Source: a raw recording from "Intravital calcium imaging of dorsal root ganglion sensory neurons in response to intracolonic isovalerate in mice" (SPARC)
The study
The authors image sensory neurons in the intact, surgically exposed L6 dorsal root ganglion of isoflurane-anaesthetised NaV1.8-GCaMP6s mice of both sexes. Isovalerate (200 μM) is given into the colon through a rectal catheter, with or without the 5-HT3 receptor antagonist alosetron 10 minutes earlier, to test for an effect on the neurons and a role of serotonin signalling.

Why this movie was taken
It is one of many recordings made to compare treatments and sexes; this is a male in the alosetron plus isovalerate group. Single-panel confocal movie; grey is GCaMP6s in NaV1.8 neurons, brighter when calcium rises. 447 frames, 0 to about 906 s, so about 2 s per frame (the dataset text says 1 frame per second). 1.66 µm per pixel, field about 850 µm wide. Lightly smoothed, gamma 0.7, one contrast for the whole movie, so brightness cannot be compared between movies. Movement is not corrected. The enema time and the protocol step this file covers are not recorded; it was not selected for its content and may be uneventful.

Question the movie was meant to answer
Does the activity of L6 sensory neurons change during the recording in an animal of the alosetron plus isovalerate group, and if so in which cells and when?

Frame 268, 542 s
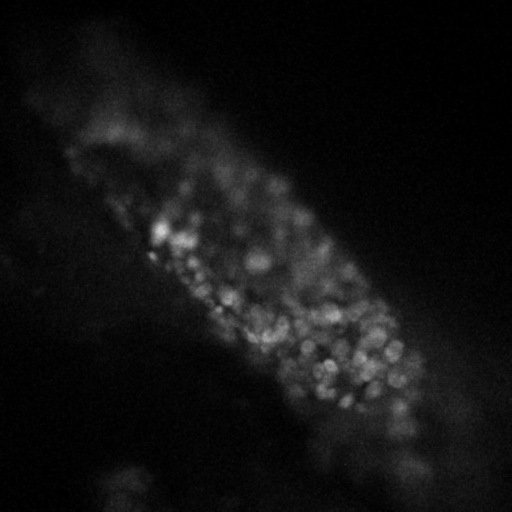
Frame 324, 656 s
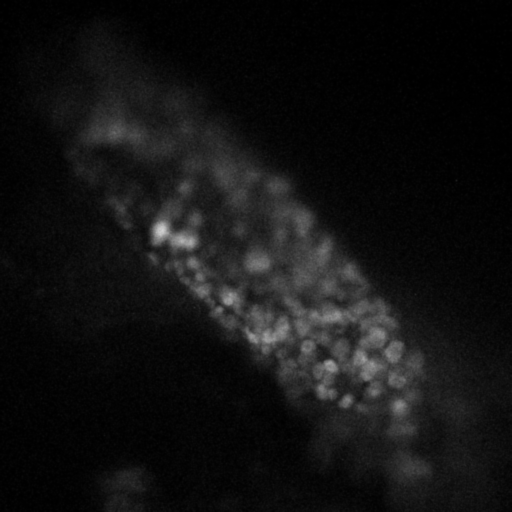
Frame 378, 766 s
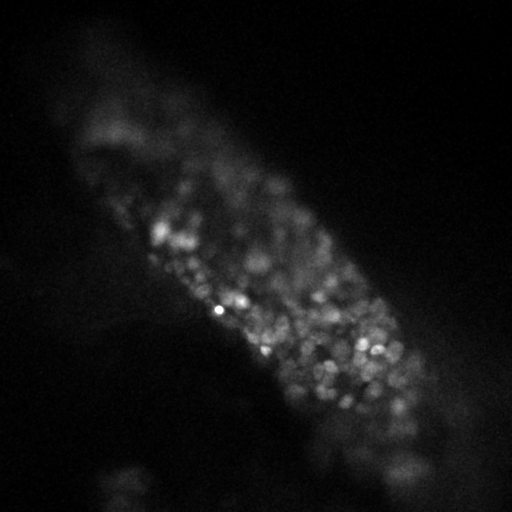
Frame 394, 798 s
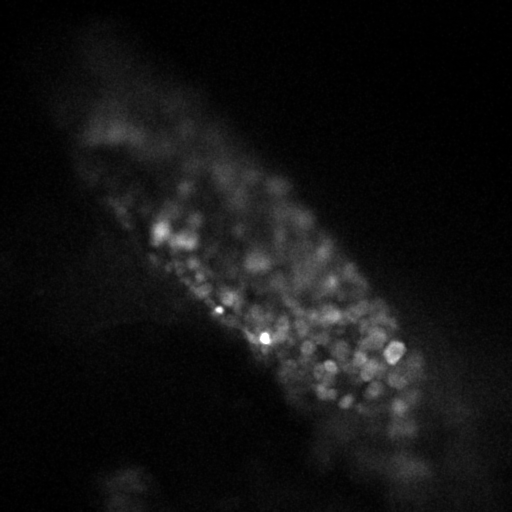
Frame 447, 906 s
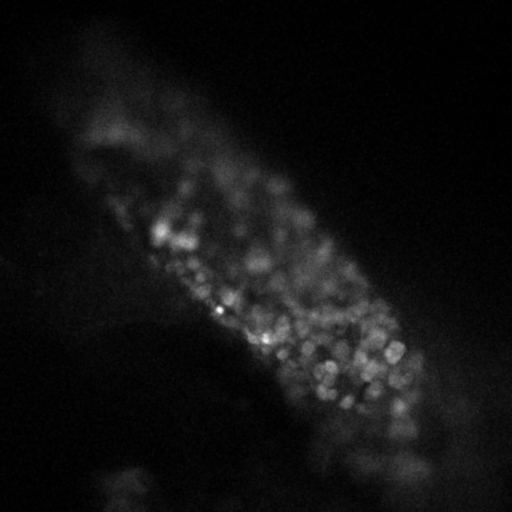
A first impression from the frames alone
The co-active group splits into two sub-ensembles that share a common pair. At 766 s the close-up shows the inside-margin soma, the small soma below the margin cluster and the pair beside the large neuron as the strong responders, while the two deep somata rise weakly and the large neuron does not join. At 802 s the pattern is largely reversed: the large neuron saturates and the two deep somata are strong, the same pair flares, and the inside-margin soma stays near baseline. At 35 s both sets fired together; at 97-102 s the inside-margin set was active without the large neuron. This suggests (inference) at least two overlapping drives, such as two receptive fields or two stimulus components, rather than one drive of varying strength, since a simple strength scale cannot reverse the ranking of cells.

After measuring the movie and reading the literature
Two bursts share neurons but swap two cells
In a living mouse's sensory ganglion, two brief group bursts 36 seconds apart shared most of their neurons, but one cell that fired hardest in the first nearly dropped out of the second while a large, mostly solitary cell silent in the first lit up fully; a true split into two teams of cells was not shown.

Do L6 sensory neurons that flash together split into two overlapping sub-ensembles? The test that matters came out against it. On 36 automatically found cells, a second shared pattern across six events is not detected (23 joining cells, p = 0.42), and the two key events are positively related: 6 cells strong in both, 1 only in the first, 4 only in the second. Tests on stimulus times and receptive fields cannot be run.

What is seen is narrower and real. At 766 s (frame 378) the inside-margin soma rises 387% and the large edge neuron does not change; at 802 s (frame 396) the large neuron rises at least 243% and the inside-margin soma 43%. This is two cells in one pair of events; a strong large neuron with a weak inside-margin soma occurs in 1 of 6 core volleys. Focus, drift and light bleed do not produce it. The movie is one smoothed, clipped plane at about 2 s per frame; clipping only understates the large neuron.

The proposed membership is partly wrong. Both deep somata respond well at both events and are shared, like the pair. The large neuron is a loner: 13 of 16 onsets have at most one companion. The 802 s event is staggered, with a slow neuron, a deep soma and the large neuron starting 4-10 s before the rest.

A fixed strength scale is therefore excluded for these two cells, but that does not require two ensembles. The inside-margin soma joins 4 of 4 events about 60 s or more after its own last burst and 0 of 3 events 24-40 s after. That pattern appears in only 1 of 7 cells, so it is a lead for adaptation, not proof. The large neuron has separate activity of its own, which meets 2 of 6 volleys (p = 0.10). I favour one core group with unreliable, partly history-dependent joining plus an independently active large neuron (about 55%), over two driven sub-ensembles (about 20%). The 35 s event came with a real tissue jump and should not be pooled.

One of five other movies, from a second male, is more suggestive: two events match (rho 0.47) and a third matches neither, which recency does not explain for 4 of 5 cells. But one of its events was below threshold and it drifts. The other four do not test it.

The record is silent and the parent paper could not be opened. The nearest paper opened, PMC12140901, describes clustered firing after nerve injury and none in sham mice; what is left as new is group bursts without deliberate nerve injury and a single measured swap. Selective L6 colorectal afferents are known (PMC6513768). Decisive next step: separate colon distension and bladder filling, repeated more than 60 s apart.

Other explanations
1. Two overlapping sub-ensembles with distinct drives (the first reader's reading), ~20%. For: a fixed strength scale cannot give the A-L reversal; in a second movie event 83 differs from 72 and 191 and recency does not explain it. Against: structure test negative on automatic cells (p = 0.42), 378 and 396 positively correlated, deep somata on both sides, swap seen once. Needed and not possible here: stimulus times, receptive fields, more events.
2. Independent trial-to-trial unreliability of each cell in one drive, with chance overlap of L, ~18%. For: L-volley overlap 2 of 6, shift p = 0.10. Against: L's two largest bursts both fall on volleys.
3. Coupling between neighbours or vessel movement, ~5%. Against: members up to 279 µm apart, L alone leaves its neighbour P2 unchanged, no displacement at 378. Vessels are not visible, so vessel motion is untested.
4. Optical or processing artefact, ~2%. Clipping only understates L; focus, shift and bleed checks are clean. One thin confocal plane could hide members but not swap A and L.
5. Body movement as stimulus: supported only at 35 s, untested for 766 and 802 s.

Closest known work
Nearest: PMC12140901 (opened), clustered firing of adjacent DRG neurons in vivo. Same: spontaneous synchronous bursts in an exposed DRG. Differs: L4 after nerve injury, linked to vessel motion, stated never to occur in sham mice; passages read do not compare membership between bursts. Left as new: bursts in an L6 ganglion without deliberate nerve injury, with one measured swap of two members.
PMC6513768 (opened): 791 colorectal afferents in mouse L5-S1 DRG (90.8% in L6) fall into four mechanosensitive classes. Same: selective responses within one ganglion. Differs: ex vivo, applied stimuli, no spontaneous events.
PMC10030710 (opened): some L6/S1 neurons innervate both bladder and colon. Anatomy in rat, no activity.
PMC6625980 (opened): spontaneous activity in ~4% of DRG cells under anaesthesia; no ensembles in the passages read.
PMC5106201 (abstract only): modality-specific DRG subsets.

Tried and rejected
Two clean sub-ensembles: not supported. Hand-picked evidence for them (rank test p = 0.03-0.09 and two-component factorisation tilting D1 and D2 to L; rho 0.81 for 49 vs 378) weakened with automatic cells (p = 0.42; rho 0.47, and 396 also matches 49 at 0.38). Adaptation as a general rule: only A fits, 1 of 7 cells. Bleed from L: rejected. Focus or drift at 378/396: rejected. Rhythmic cells T, G and B (events every ~10-43 frames) were left out; T, bright at 97-102 s, is a different cell (280,353) from S (264,349). In other3 many detected points lie outside tissue, so its count is unreliable. Data limits: already smoothed, gamma-coded and clipped before I saw them; ~2 s per frame, so onset order finer than that is unknown; the 378/396 pair was chosen because it looked reversed.

